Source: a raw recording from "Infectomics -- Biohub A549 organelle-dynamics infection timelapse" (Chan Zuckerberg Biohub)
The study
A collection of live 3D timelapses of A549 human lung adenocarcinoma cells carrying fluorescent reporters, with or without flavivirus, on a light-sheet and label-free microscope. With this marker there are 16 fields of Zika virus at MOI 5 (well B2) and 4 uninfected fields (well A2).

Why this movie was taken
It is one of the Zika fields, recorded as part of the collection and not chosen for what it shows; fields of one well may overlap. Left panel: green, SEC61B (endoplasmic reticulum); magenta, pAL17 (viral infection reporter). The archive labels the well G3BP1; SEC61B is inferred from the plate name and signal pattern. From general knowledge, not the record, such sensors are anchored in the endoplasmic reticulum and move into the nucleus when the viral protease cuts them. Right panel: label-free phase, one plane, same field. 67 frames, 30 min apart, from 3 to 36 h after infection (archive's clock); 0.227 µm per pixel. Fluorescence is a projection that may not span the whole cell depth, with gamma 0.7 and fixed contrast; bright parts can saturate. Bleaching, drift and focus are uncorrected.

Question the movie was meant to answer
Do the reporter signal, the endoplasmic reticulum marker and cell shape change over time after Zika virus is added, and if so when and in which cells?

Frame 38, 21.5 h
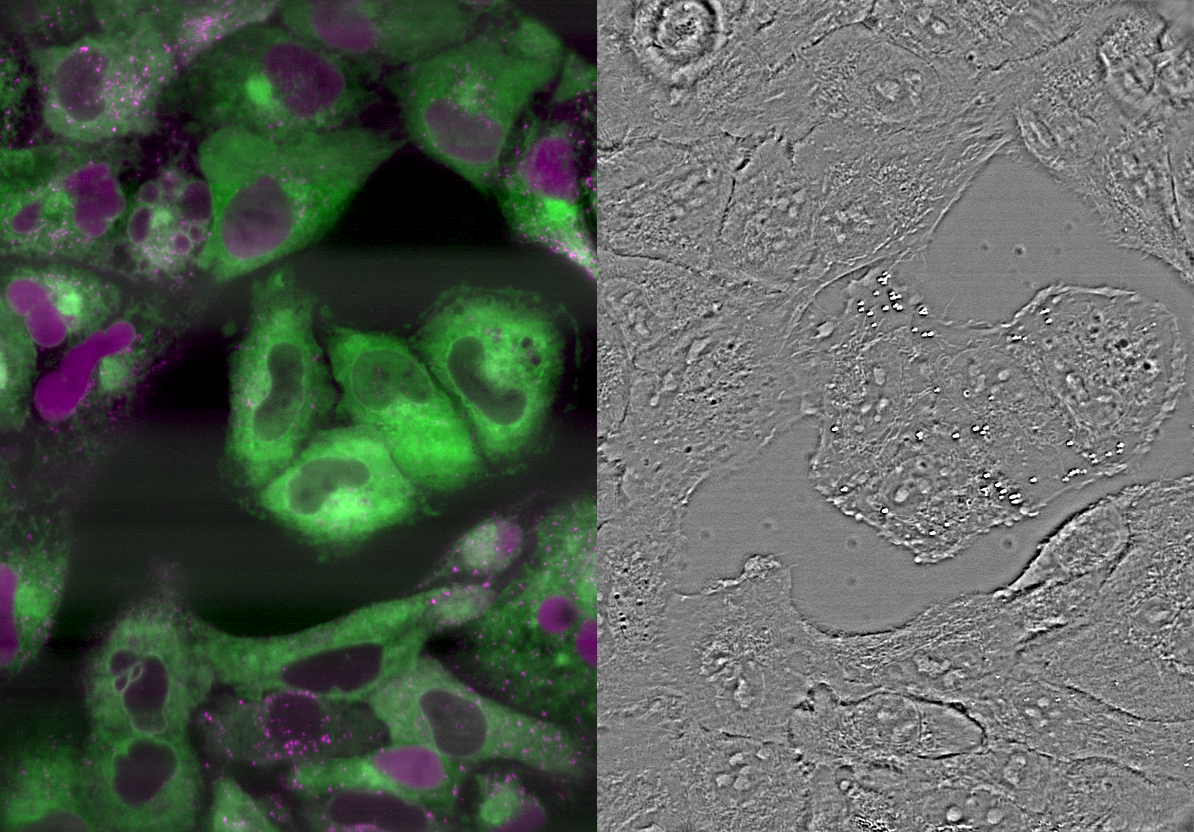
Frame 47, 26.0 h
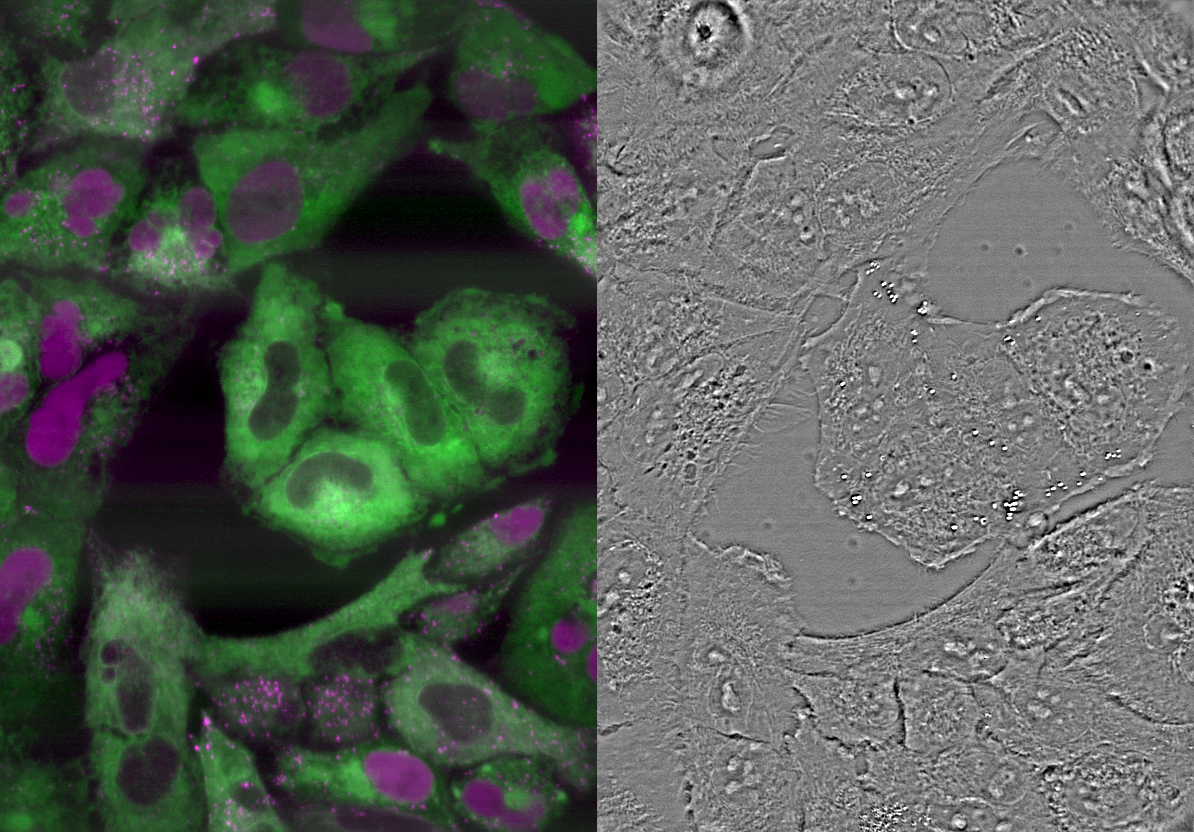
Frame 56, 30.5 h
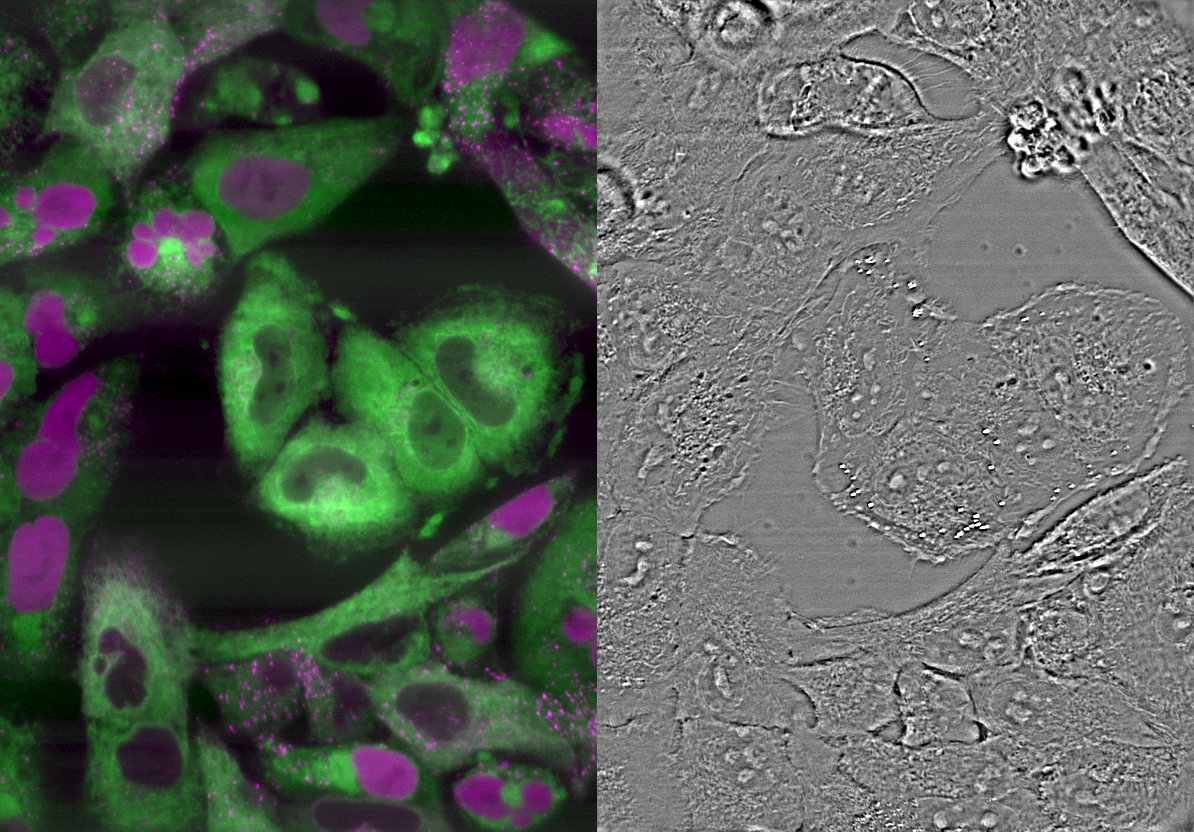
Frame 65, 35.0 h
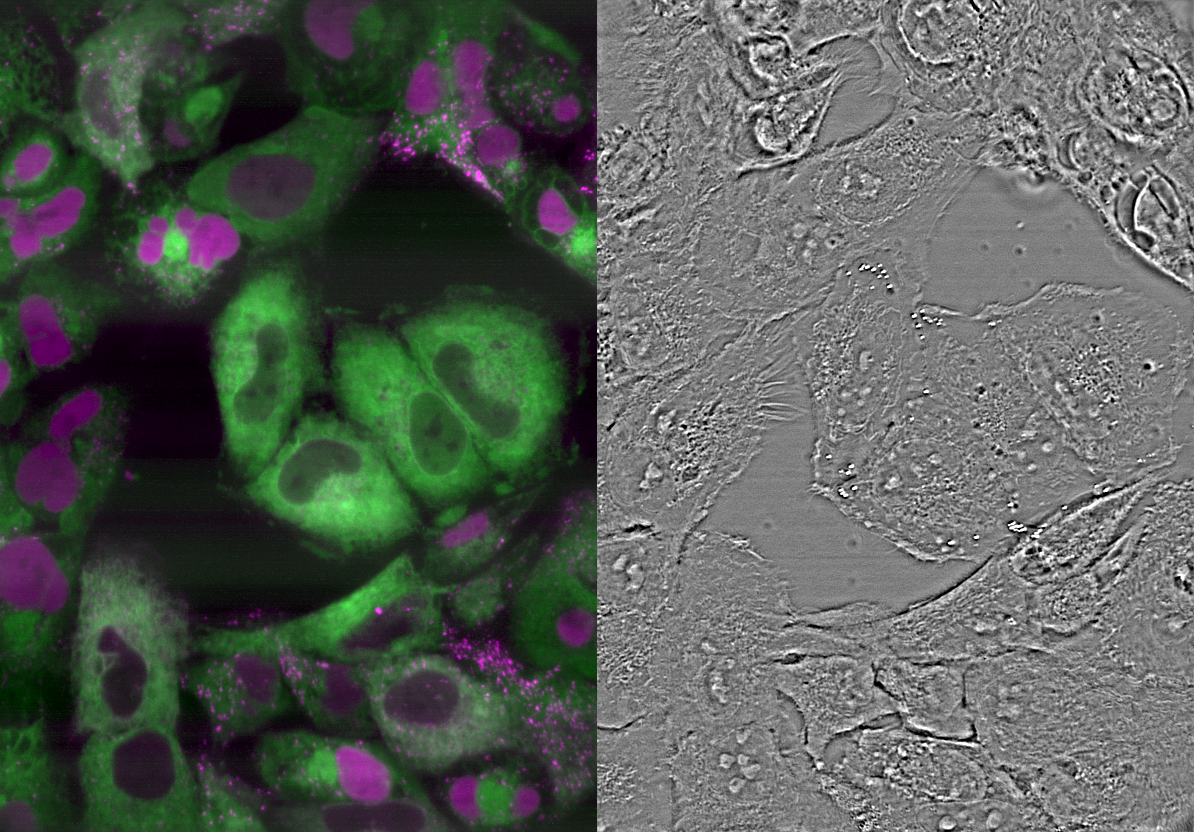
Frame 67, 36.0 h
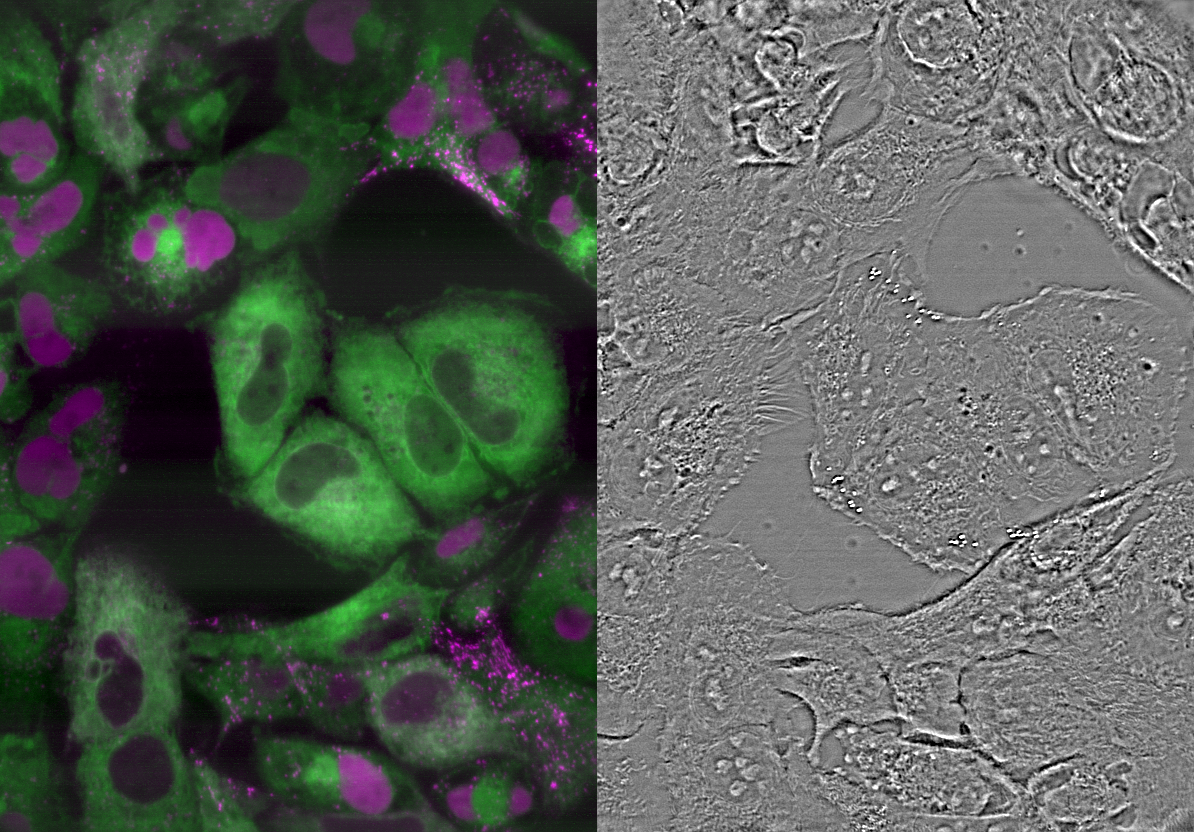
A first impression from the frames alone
Possible ring-shaped or two-lobed nucleus enclosing a ball of SEC61B-rich ER. Seen: a pAL17-positive nucleus is bent around a round SEC61B ball by 26 h; from about 30 h signal lies on both sides of the ball and the arrangement holds to 36 h while the ball enlarges. Inference: the ER mass may sit in a hole through the nucleus or in a deep cleft. The rosette has a similar hub, so two daughters of different divisions converge on the same geometry. Known: flavivirus replication membranes can gather next to the nucleus, and ring-shaped nuclei can arise at mitotic exit without virus.

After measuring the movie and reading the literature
Nucleus folds around a virus-associated membrane ball
In one Zika-exposed lung cell, the nucleus wraps like a horseshoe around a ball of endoplasmic reticulum; it is an open cleft rather than a ring, its late two-lobed look may come from the viewing depth, and it resembles a known effect of Zika.

Zika virus gathers the endoplasmic reticulum (ER) of its host into a compact body beside the nucleus. The first reader saw one cell whose nucleus curled around such a body, and asked whether the nucleus might be a ring. Two tests that would settle this, a through-focus stack and a stain for viral RNA, cannot be run here.

The arrangement is real in this one cell. It arises from a division at about 15 h, and by 16.5 h its pAL17-positive nucleus lies against an ER mass. From 24.5 h the nucleus bends around a round SEC61B ball, and nuclear signal stays on both sides to 36 h.

It does not look like a ring. With reporter puncta filtered out, the side straight above the ball never exceeds 0.54 of nuclear brightness in 19 measured frames, while a lower bridge stays at 0.50-0.86 until 33 h and then falls to 0.20-0.31. Early frames are less clear, because ball and nucleus overlap in projection. So this is a cleft, seen as a horseshoe.

The final two-lobed look is doubtful. In the single 30-minute step when the bridge is lost, the nucleus loses about a third of its integrated signal while a neighbour is unchanged, and the ball jumps in size and position. The projection may not span the cell, so tilting or contraction could produce this. Splitting is not shown.

Compact ER balls are common in the Zika fields. By eye at 32.5 h, an ER hub flanked by nuclear lobes appears in 2 of about 16 reporter-positive nuclei here and in about 3 of 21 and 1 of 25 in two other Zika fields; no compact ball was found in about 49 uninfected cells. Against a simple viral reading, about 11 of those 49 have notched or kidney nuclei, and nuclear solidity did not separate the conditions. Condensed ER goes with virus here; concavity alone does not. The counts are unblinded and come from one well of each kind.

The core is published. A 2021 study in astrocytoma cells describes a toroidal or spherical ER viroplasm around the centrosome by 24 h, with the nucleus typically distorted into a concave bean beside it. A 2023 live study shows ER clusters converging at the nucleus. The best explanation is a replication compartment seated in a nuclear cleft, possibly starting from a notch left by division. That the ball is viral membrane, and that it pushes the nucleus, is inference. What is left as new is a live view of one deep cleft.

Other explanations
1. Ring nucleus with a through-hole: under 5 percent. The side above the ball never exceeds 0.54 of nuclear brightness in 19 frames; a thin strap outside the projected depth cannot be excluded.
2. Nucleus already notched or lobed at mitotic exit, ER filling the cleft: about 35 percent as a partial cause. For: recent division, notch at 17-18 h, lobed nuclei in uninfected cells. Against: compact balls only in Zika fields.
3. Projection, tilt or contraction produces the late two-lobe look: about 70 percent for that step. For: one-frame loss of a third of nuclear signal with a stable neighbour, and a 6 um shift of the ball centre. Against: edges stay sharp.
4. Real separation into two nuclei: about 10 percent. Two nuclei from the start are disfavoured by the bridge to 33 h.
5. Ball above or below an intact nucleus as the whole explanation: about 5 percent. Red in the ball falls to 0.11-0.13 late, but 0.42-0.66 before 30 h means partial overlap then.
6. Display or focus artefact for the whole arrangement: under 3 percent; it persists for 24 frames in both channels.

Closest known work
Nearest: PMC8699624 (opened at matching passages). Zika in SNB19 cells; by 24 h ER condenses into a toroidal (60 percent of infected cells) or spherical (19 percent) viroplasm beside the nucleus, organised around the centrosome, and the nucleus is typically distorted into a concave bean-like shape. Text points to Figure 1 and Movie S1; not viewed. Same: ER body in a nuclear concavity, similar times. Differs: cell line, mostly fixed cells in these passages; no horseshoe or two-lobed progression in the passages read. Left as new: only a live record of a deeper cleft in one cell.
PMC10754076 (opened at matching passages): live Zika ER clusters converge at the nucleus into compartments of 50-300 um2. This ball is below that range to 33 h (15-49 um2) and 54-74 um2 after. No nuclear deformation in the passages read.
PMC13517270 (opened at matching passages): toroidal compartment with centrosome in its core; NS3 alone makes a similar structure. No nuclear lobing in the passages read.
PMC9640912 (abstract opening only): live ER and protease reporter for dengue.
PMC4350100 (abstract opening only): nuclear lobulation after faulty mitotic exit without virus; supports rival 2.

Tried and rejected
Threshold topology was unreliable because of reporter puncta; replaced by puncta-filtered rays. The minimum-above column of a check was not used because its window reaches past the nucleus. A generic ER-blob count lacked specificity, with up to 18 hits in an uninfected frame. An automatic cleft count outlined cytoplasm in uninfected cells and found 'clefts' there too (1-3 per frame against 3-8 in Zika fields), so it was replaced by eye counts; solidity did not separate conditions. Two searches for donut-shaped nuclei gave nothing relevant. My first reading gave more weight to a bean-horseshoe-two-lobe progression; the signal-loss test went against its last step.

